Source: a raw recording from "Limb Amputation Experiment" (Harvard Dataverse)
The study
The authors implant a window in the dorsal thorax of adult flies to image the same ventral nerve cord repeatedly. Here ten females, five intact and five with the left front leg cut off at about day 2, were followed from day 1 to day 15.

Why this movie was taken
This is one intact control, for comparison with the amputated flies. Genotype: Act88F-Rpr/+; iav-Gal4/UAS-GFP. White is GFP in axons of chordotonal (proprioceptive) sensory neurons, showing structure, not activity. The field is the front-leg (T1) region, imaged by two-photon microscopy under CO2; inferred orientation is anterior up, fly's left on image left. There are 15 frames, frame N being day N after implantation (done on the first day of adult life); frame 3 is black (no data). Scale 0.472 µm/pixel (272 x 181 µm). Each frame is a standard-deviation projection of a lightly smoothed 101-plane stack, 1 µm apart, so depth is lost. Frames are rotated and shifted into alignment; black margins were outside that day's field. Contrast and gain are fixed, without bleach correction. Daily remounting alters tilt, depth coverage and clarity, so brightness and apparent shape can change for optical reasons.

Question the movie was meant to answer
With all legs intact, how do these labelled axons look from day to day over two weeks?

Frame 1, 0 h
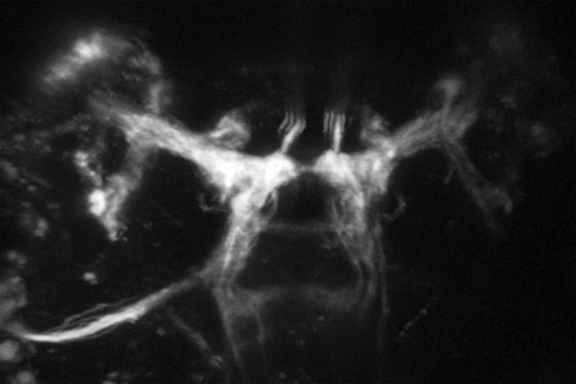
Chordotonal neurons are stretch and vibration sensors. Their cell bodies sit in the periphery, and in each leg the largest group forms the femoral chordotonal organ, which reports tibia position, movement and vibration. What glows here is their GFP-filled axons in the nerve cord, where they pass these signals to local leg circuits and, through ascending branches, to the brain. Act88F-Rpr kills the indirect flight muscles, clearing the optical path to the cord.

On day 1 both front-leg projections are already laid out as a near mirror pair. On each side a thick lateral bundle runs toward the midline and ends in a dense hub, probably packed with terminals. Fine strands leave each hub toward the neck, probably ascending axons, while others run posteriorly, and faint bridges cross the midline. A compact bundle joining from the fly's posterior left may be wing nerve; its partner is not evident on the right, and the dimmer right side could simply reflect tilt or depth.

The axons look continuous, with no clear breakup into fragments. With both front legs attached, their cell bodies should remain connected, so this fly tests whether the arbor stays intact over two weeks. Later degeneration would have to be distinguished from variation between mounts.

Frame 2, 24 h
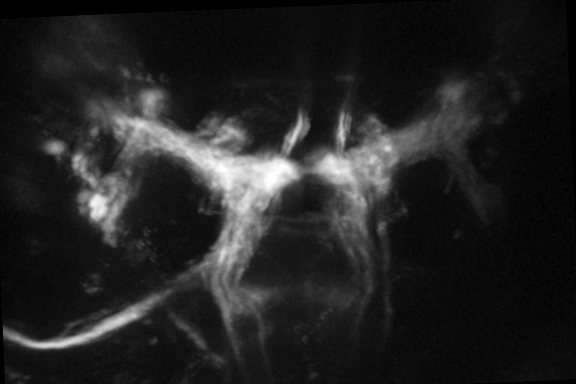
The front-leg axons keep their architecture through the second day, as expected of sensory neurons still connected to their cell bodies. Both lateral bundles run unbroken into the midline hubs, the posterior tracts remain continuous, and the probable wing nerve still joins on the fly's left. Even the small bright body beside the left bundle's posterior branch keeps its place. Fine bridges still cross the midline, so sprouting or pruning large enough to redraw the arbor is not evident.

The main loss is a diffuse patch anterior to the outer left bundle. Because the neighbouring axons are intact, changed tilt or depth coverage, or movement of tissue outside the cord, is likelier than degeneration. The probable ascending axons now form a slimmer group on each side; the comb-like strands on day 1 may partly have been one bundle displaced between planes, so their number should not be read as an axon count.

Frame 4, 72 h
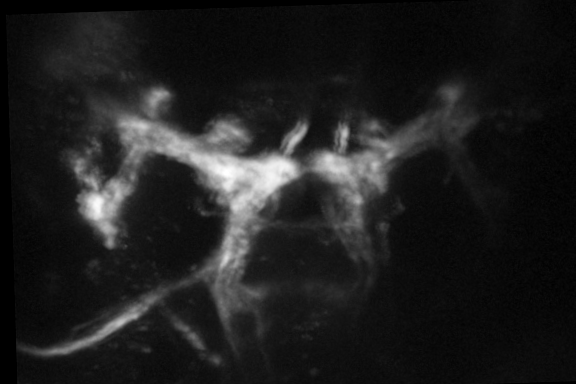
The left and right front-leg sensory axons remain in place on day 4, two days after the last usable view. Both lateral bundles still run unbroken into their midline hubs, and the short ascending bundles and the clustered bright body by the left posterior branch persist. In other flies, front-leg taste axons had vanished from this part of the cord 48 hours after the leg was cut (PMC5565368), so this interval was long enough for such damage to show; intact bundles are what axons still connected to living cell bodies should maintain.

The right posterior tracts have faded and can be followed less far, and the outermost one survives mainly as a short, patchy stretch. The loss is not only posterior: the right bundle dims by about 40% and its lateral posterior branch at least as much, and the probable wing nerve by about a third, while the left bundle loses only about a tenth and the bright body beside it brightens. Loss across the right side with gain at the left edge fits a rolled mount or lost depth coverage better than dieback, though real loss in the outer right strand cannot be excluded until it reappears. The pair of midline bridges now reads as one thin line, perhaps for the same reason.

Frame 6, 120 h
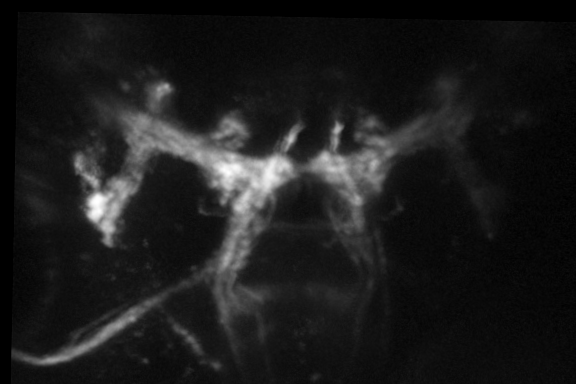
The front-leg sensory axons are being maintained, and the doubt about the right side is now largely settled. On day 6 the outer right posterior strand, patchy on day 4, can be followed as a thin continuous line, and its inner neighbours also run further back. Several tracts recovering together along their old paths argues that the axons were there all along and poorly captured, rather than dying and regrowing. The right bundle's lateral posterior branch is also easier to trace.

Both main bundles are dimmer but unbroken, the left by about a fifth and the right by about a quarter since day 4, and both hubs have dimmed too. A one-sided tilt does not explain a fall shared by the two sides; poorer clarity or lower GFP could, while the recovering right strands show that depth coverage changed as well. A small hooked side branch beside each hub forms a near mirror pair and has been visible on both sides since day 1, so even fine processes seem stable. The thin midline bridge and a broader, fainter band behind it also remain.

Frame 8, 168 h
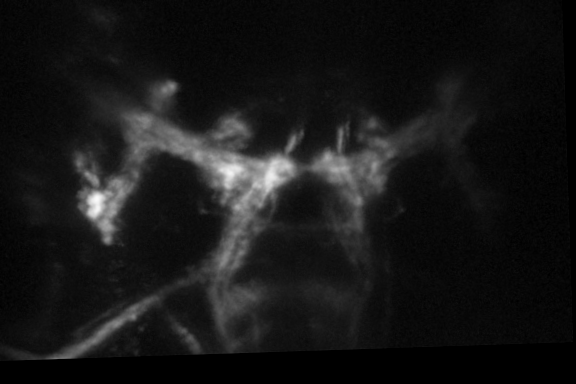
One week after the first imaging session, the chordotonal axons are still holding the same arbor, with no sign of fragmentation. Both front-leg bundles remain continuous into their hubs, the thin midline bridge persists, and the probable wing nerve still joins on the left. Its far end, like the most posterior tracts, now lies outside the field, so that shortening is not dieback.

The bundles have dimmed again: the right one has about a third of its day 2 signal and the left a little over half. The bright body beside the left branch is as bright as it was on day 2, so the fall is not uniform. Poorer clarity or depth coverage, worse on the right, probably explains much of it, although lower GFP levels could contribute. The right lateral posterior branch and the right posterior tracts have faded too, but faint stretches keep their old paths, including the outer strand. The left hook is barely traceable, while the right one can still be recognised.

The right ascending group now shows two slim parallel strands where a single one stood on day 6; several stood on both sides on day 7. Displacement between planes could split one bundle this way, so this is not evidence of sprouting.

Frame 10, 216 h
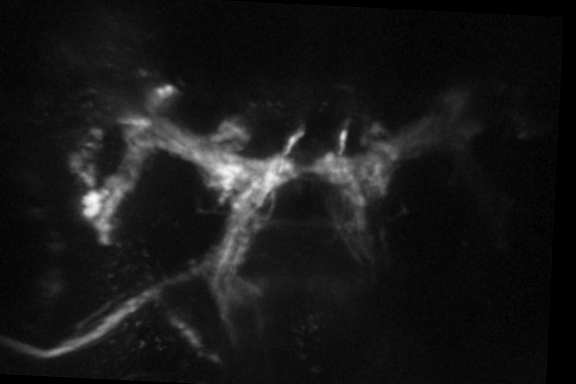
The front-leg sensory axons are still being maintained on day 10: both bundles run unbroken into their hubs, the midline bridge persists, and the left hook is distinct again, so its softness on day 8 was not loss. The left hub and both main bundles are about as bright as on day 8, so the steep dimming of the first week has slowed. The probable wing nerve is continuous to its far bend, now back in the field.

The right ascending group again reads as one slim bundle. It appeared longer and thicker on day 9, as did its left partner, so both probably shifted in and out of the sampled depth rather than growing and retracting within a day.

The posterior tracts fade out earlier on both sides and the posterior midline band has almost vanished, though that area is imaged. A loss shared by left and right tracts fits shallower coverage there better than selective dieback. A short bright streak now marks the outer end of the left bundle, as it did briefly on day 7; axons running through a differently sampled depth could produce it. Specks scattered near the wing nerve and posterior midline, more conspicuous since day 9, mostly lie off the tracts, so they are probably autofluorescent granules or cells outside the axons rather than axon fragments.

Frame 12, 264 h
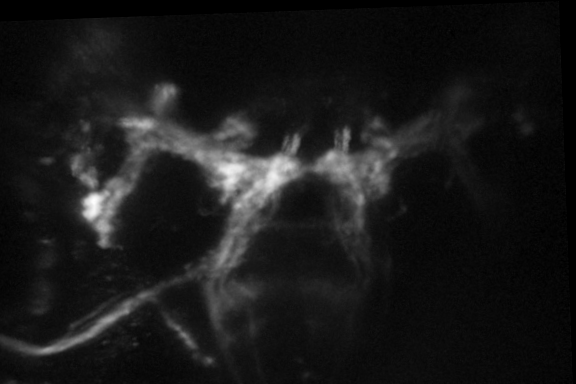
The chordotonal axons are still being maintained on day 12, and the posterior fading of day 10 now looks like missed signal rather than dieback. The posterior midline band, nearly gone then, returned faintly on day 11 and is clear again. The right posterior tracts can be followed further back, and the left ones run on toward the field edge. Fibres reappearing together along their old paths fit recovered depth coverage better than regrowth.

The ascending groups, single bundles on days 10 and 11, now appear as short parallel strands on both sides, as they have on several earlier days. Such matching changes in one day suggest that the cord or fly moved between planes, splitting each bundle's image, rather than that axons sprouted.

The thin branch off the probable wing nerve looks narrower than on day 10 but is just as unevenly bright along its length. It has been patchy on earlier days as well, so the beads are probably a standing feature of the branch, such as swellings, or of how it crosses the sampled planes, and not a first sign of breakup. The specks around it have thinned while the nerve stays whole, which also argues against their being its debris. The hooks beside the hubs persist, though softer.

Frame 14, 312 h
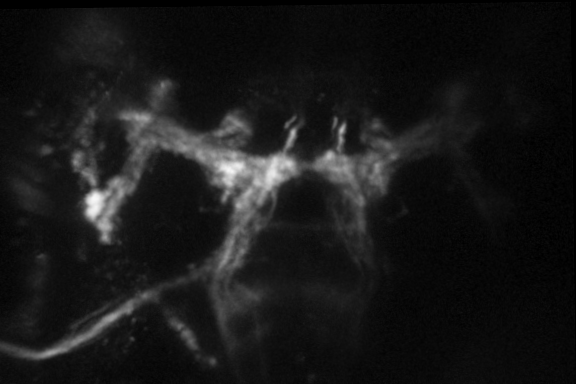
The front-leg chordotonal axons are still being maintained on day 14: both bundles run unbroken into their hubs, and the hooks and midline bridge persist. A fine curved strand along the inner edge of the left posterior tract, barely separable on day 12, is distinct again. It could already be made out on day 1 and on several days since, so it came back into sharper view and did not newly grow.

On day 13 the posterior midline band dimmed while specks became conspicuous near it and around the wing nerve; by day 14 the band was back and the specks had thinned. Days 10 and 12 showed the same trade-off, so the specks probably lie at a different depth from the band, outside the cord, with each mount favouring one or the other.

The ascending groups closed into single, kinked bundles on day 13 and now split only at their tips, again fitting displacement between planes. The thin branch off the probable wing nerve is still patchy and looks thicker, but it keeps its length and path and is no more uneven than before, so it gives no new sign of damage.

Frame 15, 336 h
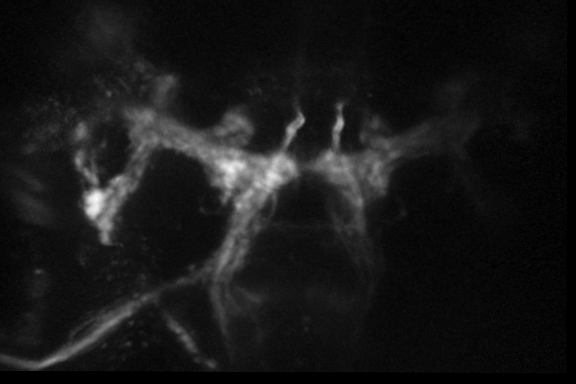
The front-leg chordotonal axons end the two weeks with the arbor they had on day 1, as expected of neurons still supplied by their cell bodies. Both bundles run unbroken into their hubs, the hooks and thin midline bridge persist, and the fine inner strand beside the left posterior tract keeps its curve.

The thin branch off the probable wing nerve is narrower than on day 14 but has the same path and the same uneven brightness, so nothing suggests progressive damage. The ascending groups have closed back into single kinked bundles on both sides, a reversal that fits displacement between planes. The bright streak at the outer end of the left bundle, present from day 10 to day 14, is gone while the bundle itself is unbroken, so it too probably depended on the depth sampled.

The right lateral posterior branch and posterior midline band have faded once more, this time with few specks near the midline. Both have faded before and at least partly recovered, so poorer coverage is likelier than dieback, though no later day can confirm it. In the amputated flies, dimming alone would therefore be weak evidence of degeneration; fragmentation, or the lasting loss of a branch on the cut side only, would be stronger. Preserved structure does not show that these axons still signal normally.

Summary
Chordotonal neurons in the legs sense stretch and vibration, and their axons carry those signals into the ventral nerve cord. GFP here reports axon structure, not firing. On day 1 (0 h) both front-leg bundles already reached dense hubs beside the midline, where they probably synapse. Slim, probably ascending bundles left the hubs toward the neck, other tracts ran posteriorly, and a probable wing nerve joined on the left; iav-Gal4 is known to label a chordotonal organ in the wing's radius (PMC12975126).

This architecture persisted through day 15 (336 h), with no usable view on day 3 (48 h). Right posterior tracts faded on day 4 (72 h), recovered on day 6 (120 h), and faded again on days 8 and 10. They and the posterior midline band were clearer on day 12 (264 h), and the band was faint again at the end. Reappearance along the same paths fits changing tilt or depth coverage better than dieback and regrowth. The ascending bundles alternated between single and multiple strands, probably through movement between planes. The main bundles dimmed mostly in the first week: by day 8 (168 h) the left had about half its day 1 signal and the right about a third, after which both changed little. The bright body beside the left branch did not follow this fall, so it was not uniform; optics and lower GFP cannot be fully separated.

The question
With all legs attached, the main axons look continuous and keep their layout for two weeks, while brightness and fine detail vary between days. The movie answers this clearly for large bundles and partly for fine or deep processes. Days 1, 4, 8, 12 and 15 show the stable bundles and hubs; days 4 and 6, and 10 to 12, show fading followed by recovery. The right lateral posterior branch and the posterior midline band are weak on day 15, so late loss there cannot be excluded. Other intact flies of the dataset show the same pattern: in one, the right side nearly disappears by days 6 to 9 and is bright again by day 15. In two amputated flies, by contrast, the lateral posterior branch on the cut side breaks up or disappears within days and does not recover, while the main bundle there dims but stays traceable. The bundle therefore probably includes axons that the cut did not sever. Structure alone does not show that signalling is normal.

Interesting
1. A small hooked branch beside each hub forms a near mirror pair and is seen from day 1 to day 15. Small side branches, of variable shape, lie in the same place in other flies, and in one amputated fly a faint one on the cut side was gone by day 4 while the right one lasted to day 15. It may be a stereotyped branch of front-leg axons. I am fairly confident that it persists, but unsure of its identity. Sparse labelling of sensory subtypes would test this.

2. The left arbor is brighter in every view, and the clustered bright body on its lateral posterior branch has no equally bright right partner. At least two other intact flies show the same bias, so a shared cause such as implant position, tilt or window clarity is likelier than this fly's own anatomy; a consistent real difference is possible. Imaging at several tilts, then dissecting and staining the same cord, would separate these.

3. Both ascending groups switch between single, kinked bundles and parallel strands, often together, and an amputated fly shows the same splitting on both sides. The cord probably moves during the stack, perhaps from gut or other body movement under CO2. I am moderately confident about movement, but its source is a guess. Fast single-plane imaging, with gut movement recorded alongside, would test it; a motionless, fixed cord should show the true strand number.

